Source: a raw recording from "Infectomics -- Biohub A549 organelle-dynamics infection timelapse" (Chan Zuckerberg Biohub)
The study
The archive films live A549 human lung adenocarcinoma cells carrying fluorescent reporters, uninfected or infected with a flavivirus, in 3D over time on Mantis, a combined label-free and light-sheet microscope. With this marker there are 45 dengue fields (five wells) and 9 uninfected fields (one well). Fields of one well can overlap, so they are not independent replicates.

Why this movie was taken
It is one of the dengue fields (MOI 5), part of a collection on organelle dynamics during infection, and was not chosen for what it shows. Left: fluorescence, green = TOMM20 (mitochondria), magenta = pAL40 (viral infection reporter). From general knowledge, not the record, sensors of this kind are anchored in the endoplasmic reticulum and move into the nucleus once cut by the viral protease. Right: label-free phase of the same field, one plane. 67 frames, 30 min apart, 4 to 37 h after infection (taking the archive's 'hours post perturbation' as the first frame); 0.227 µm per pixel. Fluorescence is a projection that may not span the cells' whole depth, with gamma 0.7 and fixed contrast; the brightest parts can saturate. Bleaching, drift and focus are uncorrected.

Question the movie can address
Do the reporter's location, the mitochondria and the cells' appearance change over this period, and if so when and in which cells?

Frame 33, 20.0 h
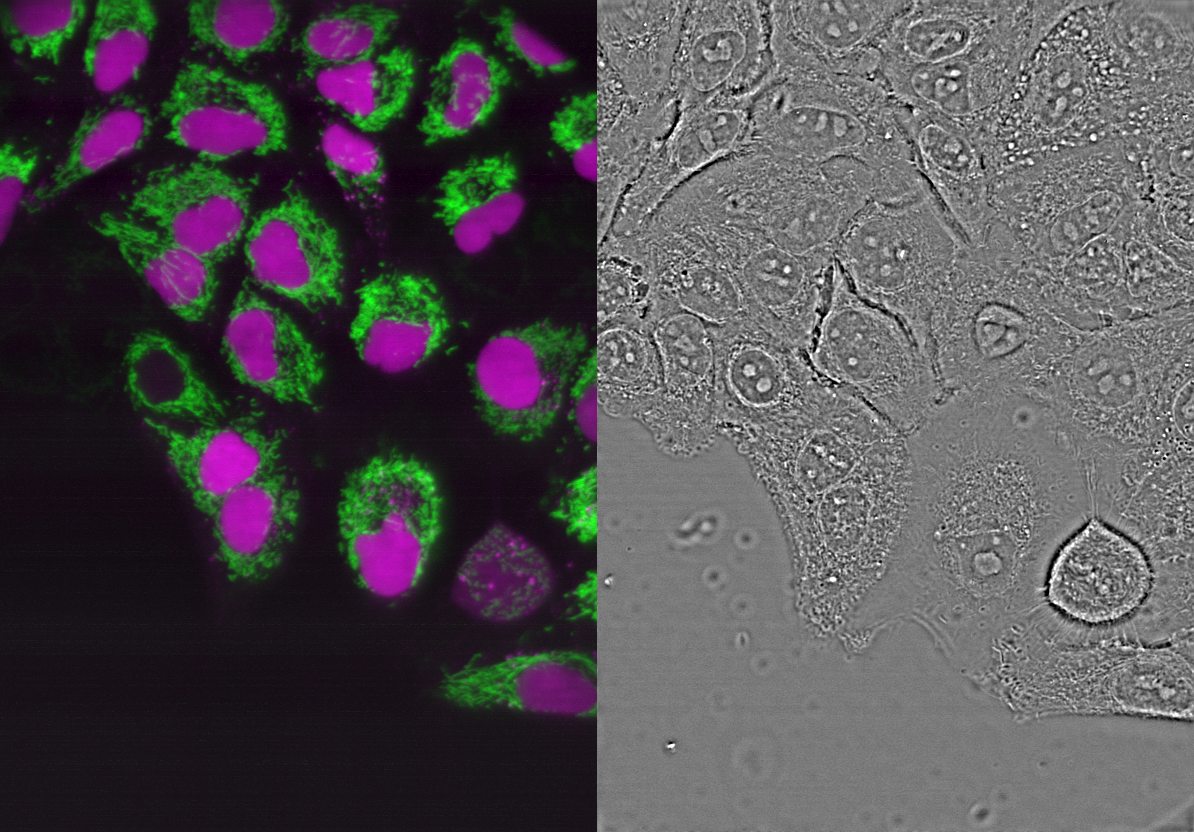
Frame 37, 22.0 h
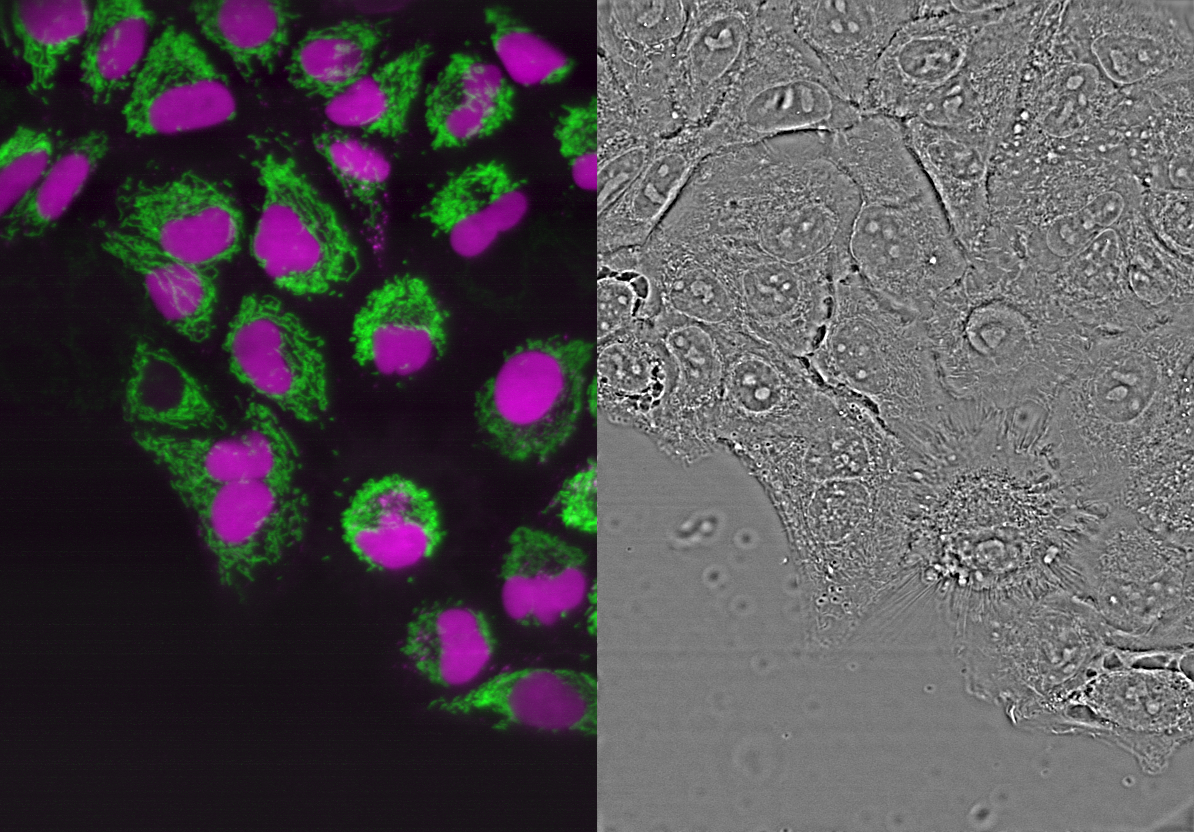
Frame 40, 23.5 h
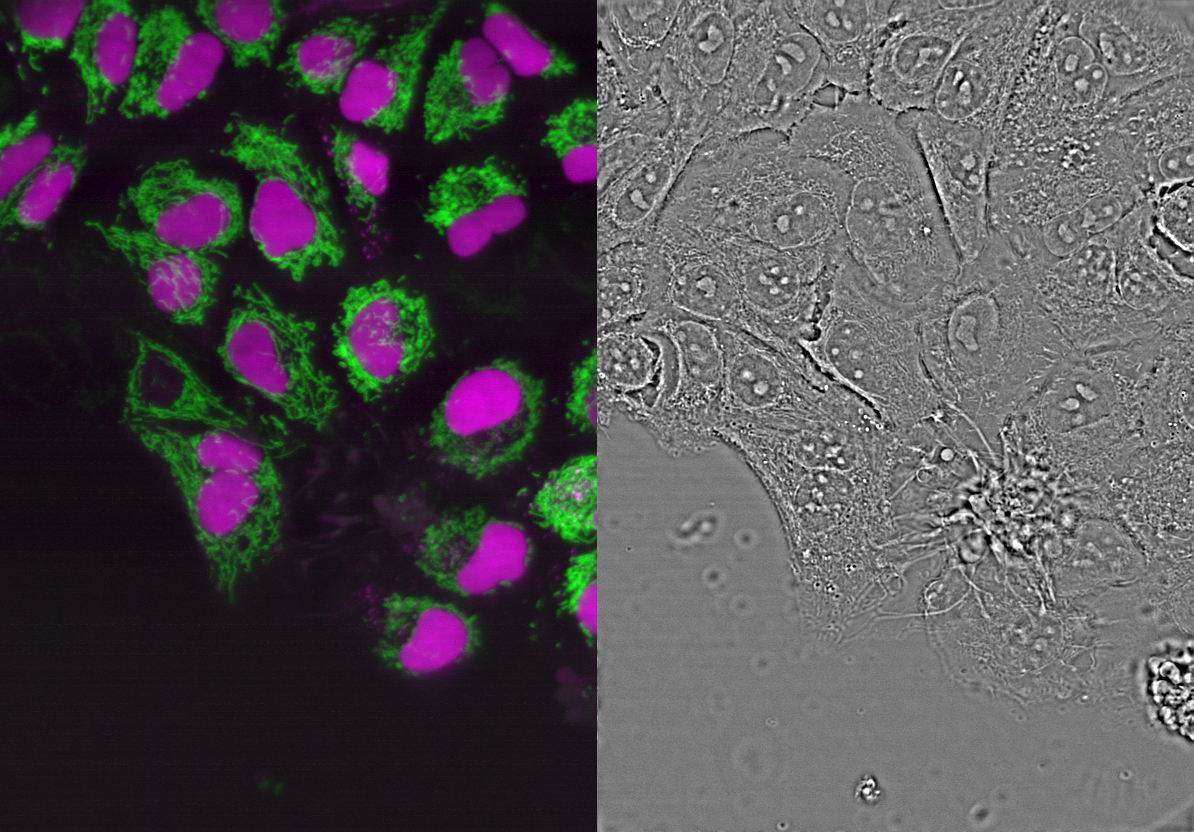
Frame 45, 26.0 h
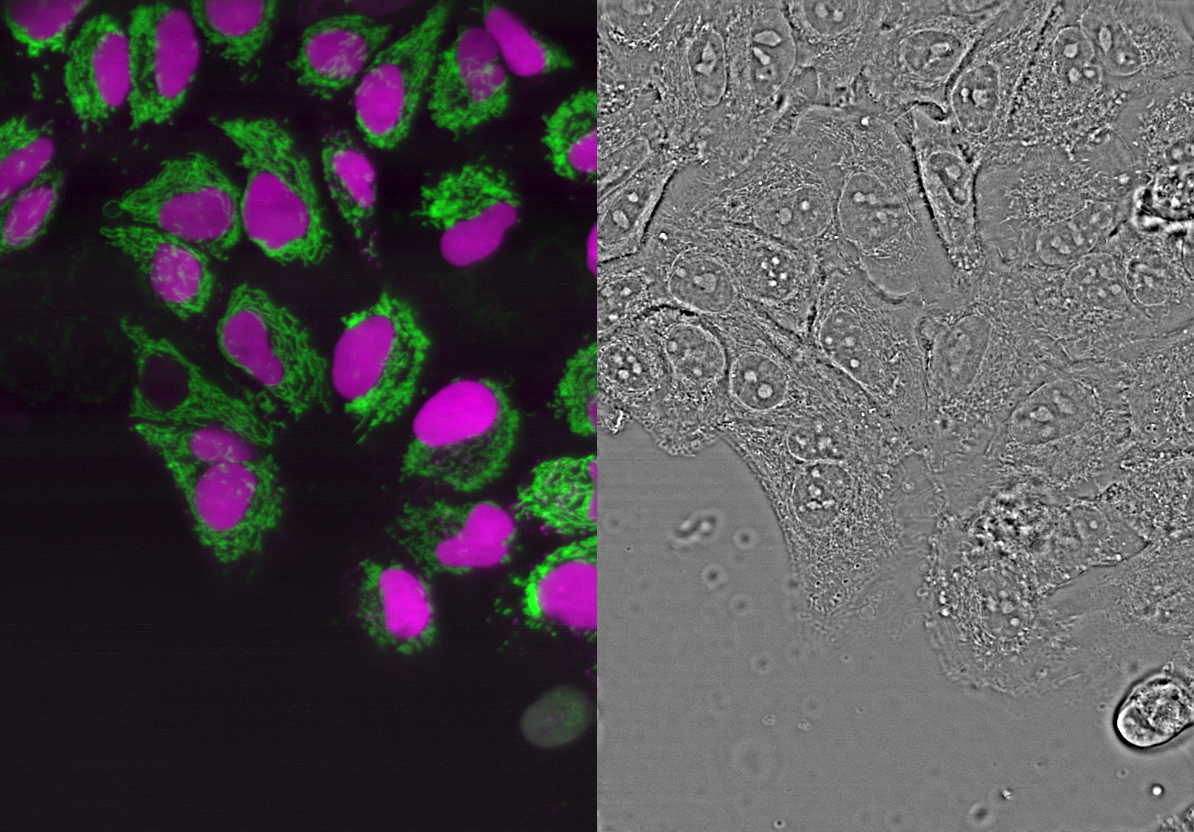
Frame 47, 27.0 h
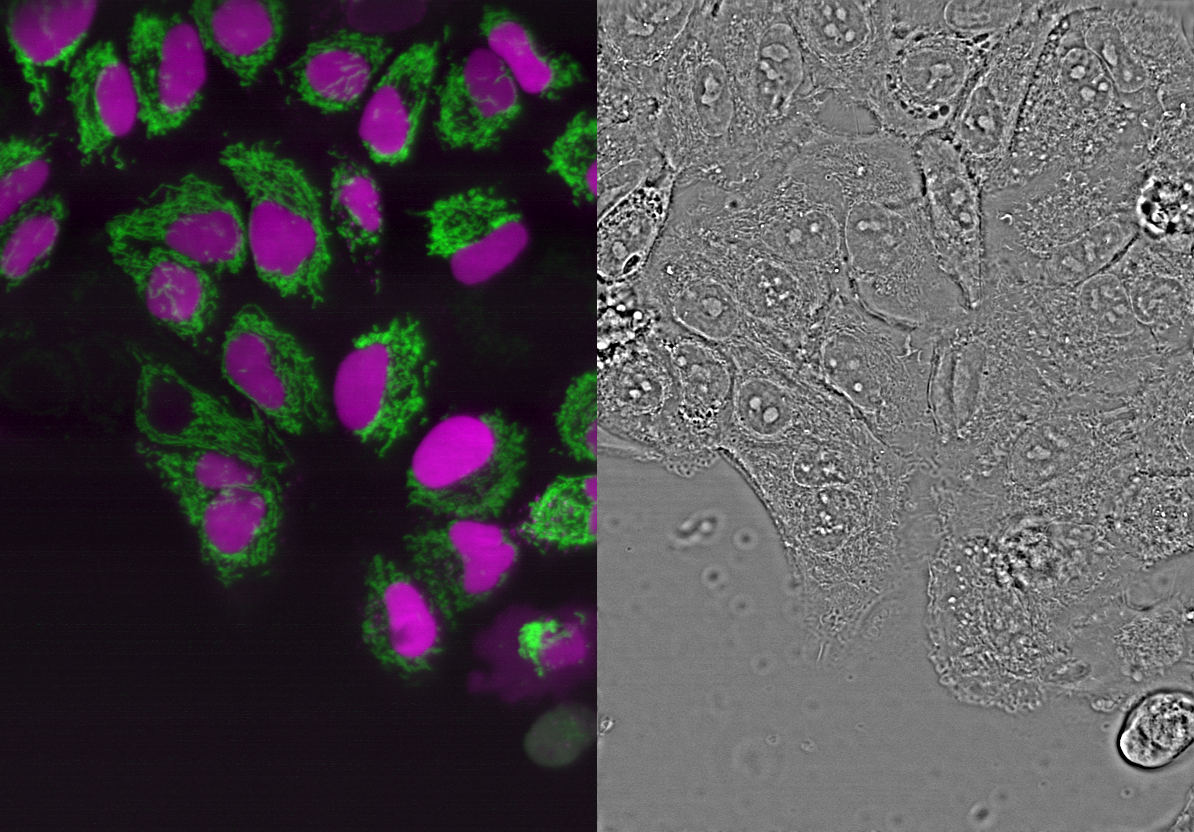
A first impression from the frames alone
Episodic, reversible filling of whole cells with phase-dark, thin-walled vacuoles, becoming lasting after about 33 h. Seen: from about 20 h single cells fill with round compartments while their nuclei stay intact. Several cells flatten and recover within hours, whereas episodes from 33 h persist to 37 h. Cells without nuclear reporter take part. Notes from other fields say such compartments multiply in two other dengue fields but not in three uninfected ones. Known: ER dilation, macropinocytosis and endolysosomal swelling can all vacuolate cells, and vacuolating death is reported for some flaviviruses. Inference: recovery argues against a simple one-way death programme. The cell may cross a reversible threshold of ER, ion or endolysosomal stress, and lose the ability to reset late in infection. Retraction gaps at cell margins can mimic some of these compartments.

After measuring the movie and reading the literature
Dengue-exposed cells fill with vacuoles; many recover
In one field from each of four dengue wells, individual lung cells filled with dark, fluid-looking compartments from about 20 hours after virus was added; 11 of 19 closely followed episodes cleared, in about 2.5 to 4 hours, and 7 were still present when filming ended, whereas two fields of uninfected cells showed none.

Cells that fill with bubbles are usually read as dying. In these dengue-infected A549 cultures many empty again. What is untested comes first: which compartment swells, whether each vacuolated cell is infected, whether dying neighbours trigger it, and whether it is absent from other uninfected wells.

I scored 19 episodes in one field from each of four dengue wells: 11 cleared, in about 2.5-4 h, one mostly cleared, and seven were present when filming ended. The scoring was unblinded and not exhaustive. In the main movie a left-edge cell starts at 27 h, is packed with compartments until 29 h and is smooth by 30.5 h; dark area around it goes from 3.6% to 11.3% and back to 4.9%. Two uninfected fields, from one well, show no such episode. A detector gives 4.1-15.2 clustered compartments per frame in dengue fields at 28-37 h and 0.2-0.8 in controls, with no dengue excess at 4-12 h; debris inflates the dengue figures.

The compartments are inside cells: mitochondria lie in their walls or inside their ring, and one dark sphere matches a hole in the nuclear reporter. Phase is one plane and fluorescence a projection, so overlap in depth is not proven, and some cracks are gaps between cells. Projection, drift or focus could not make single cells fill and empty beside sharp, unchanged neighbours; no common timing appears in five of six dengue pairs.

Against a harmless reading: two of the 11 cleared cells may have died later, one is obscured, and seven episodes have no outcome. Seven of 11 were intact at least 4 h later. Against my first draft: of episodes starting before 30.5 h, 11 of 12 cleared; of later ones, none of seven cleared fully. So longer late episodes are suggested, but follow-up was 1.5-6.5 h, and a B4 cell that began at 34.5 h was mostly clear by 37 h. A lost ability to reset is speculation. Left-edge cells carry almost no reporter, so the link is to infection of the culture.

BK polyomavirus causes transient endolysosomal vacuolation, late on around lysed cells; Zika is reported to cause ER vacuoles ending in death (review). Searches of openly licensed abstracts found no report of clearing episodes in dengue-infected epithelial cells. The record has no paper. What is left as new is the single-cell clearance in dengue. The decisive test is ER-lumen, LAMP1 and dextran markers through an episode, with viral antigen stained in the same cell.

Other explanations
1. Retraction gaps: explain elongated cracks (upper-edge neighbour f52-58; crescents in B3, a check, so some B3 persistence may be gaps), not the honeycombs with mitochondria in the walls or spherical vacuoles in B3. About 5% for the main cases.
2. One-way paraptosis-like death: 11 of 19 episodes cleared and 7 of 11 cells stayed intact for 4 h or more; but 2 of 11 may have died later and 7 of 19 had no outcome by the end. About 20% that the episodes are nonetheless an early step to death.
3. Response to dying neighbours, as in BK polyomavirus: a neighbour dies at f46 and the adjacent cell vacuolates at f47; debris lies beside vacuolating cells in A3. The upper-edge cell has no debris beside it. Not tested statistically; about 35% as a contributor.
4. Plate-wide disturbance: time courses correlate in one of six dengue pairs (B3-A3 r=0.54, exceeding all shifts tried), not in the others (-0.28 to 0.06). Uninfected fields negative. About 5%.
5. Soluble factor acting on uninfected cells: the left-edge cells barely carry reporter, so their infection is unknown. Open.
6. Difference between wells not due to virus: only one uninfected well. About 10%.

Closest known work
Nearest, PMC11581322 (passages opened): BK polyomavirus gives transient vacuolation in human kidney cells, of endolysosomal origin; a late wave surrounds lysed cells and has little effect on death. Same: virus, a subset of cells, transient. Differs: non-enveloped DNA virus, very high dose, compartment identified, other cell type. Left as new: dengue, A549, and clearance in about 2.5-4 h followed in single cells.
PMC6971992 (passages opened): review citing Monel et al. 2017 (EMBO J; not opened) for Zika-induced ER-derived vacuoles ending in paraptosis-like death. Same: flavivirus, massive vacuoles. Differs: Zika, ends in death.
PMC7508361 (abstract opening only): Zika in human muscle cells, caspase-independent effects; full text not read.
PMC10803372 (abstract only): rapid, reversible vacuolation when PIKfyve is inhibited; no virus.
PMC8121593 (abstract only): vacuoles in monocytes exposed to dengue in whole blood.
PMC9640912 (abstract only): live dengue protease reporter and ER imaging; vacuolation not mentioned in the opening shown.

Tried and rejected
A looser dark-blob detector picked up nuclei and debris and gave false counts in controls; replaced. Common timing across wells: one of six pairs correlated. Reporter in vacuole walls: no visible signal in the red channel. In my first draft I called late persistence unsupported; counting by start time (11 of 12 early cleared, 0 of 7 late fully cleared) makes it suggestive but censored. One B4 cell holds a few dark spheres beside its nucleus on and off from about f33, possibly f17, to f67: a long-lasting, different pattern, not counted among the 19. Link to neighbour death was not tested statistically. Field A4 and two listed control fields were not opened.

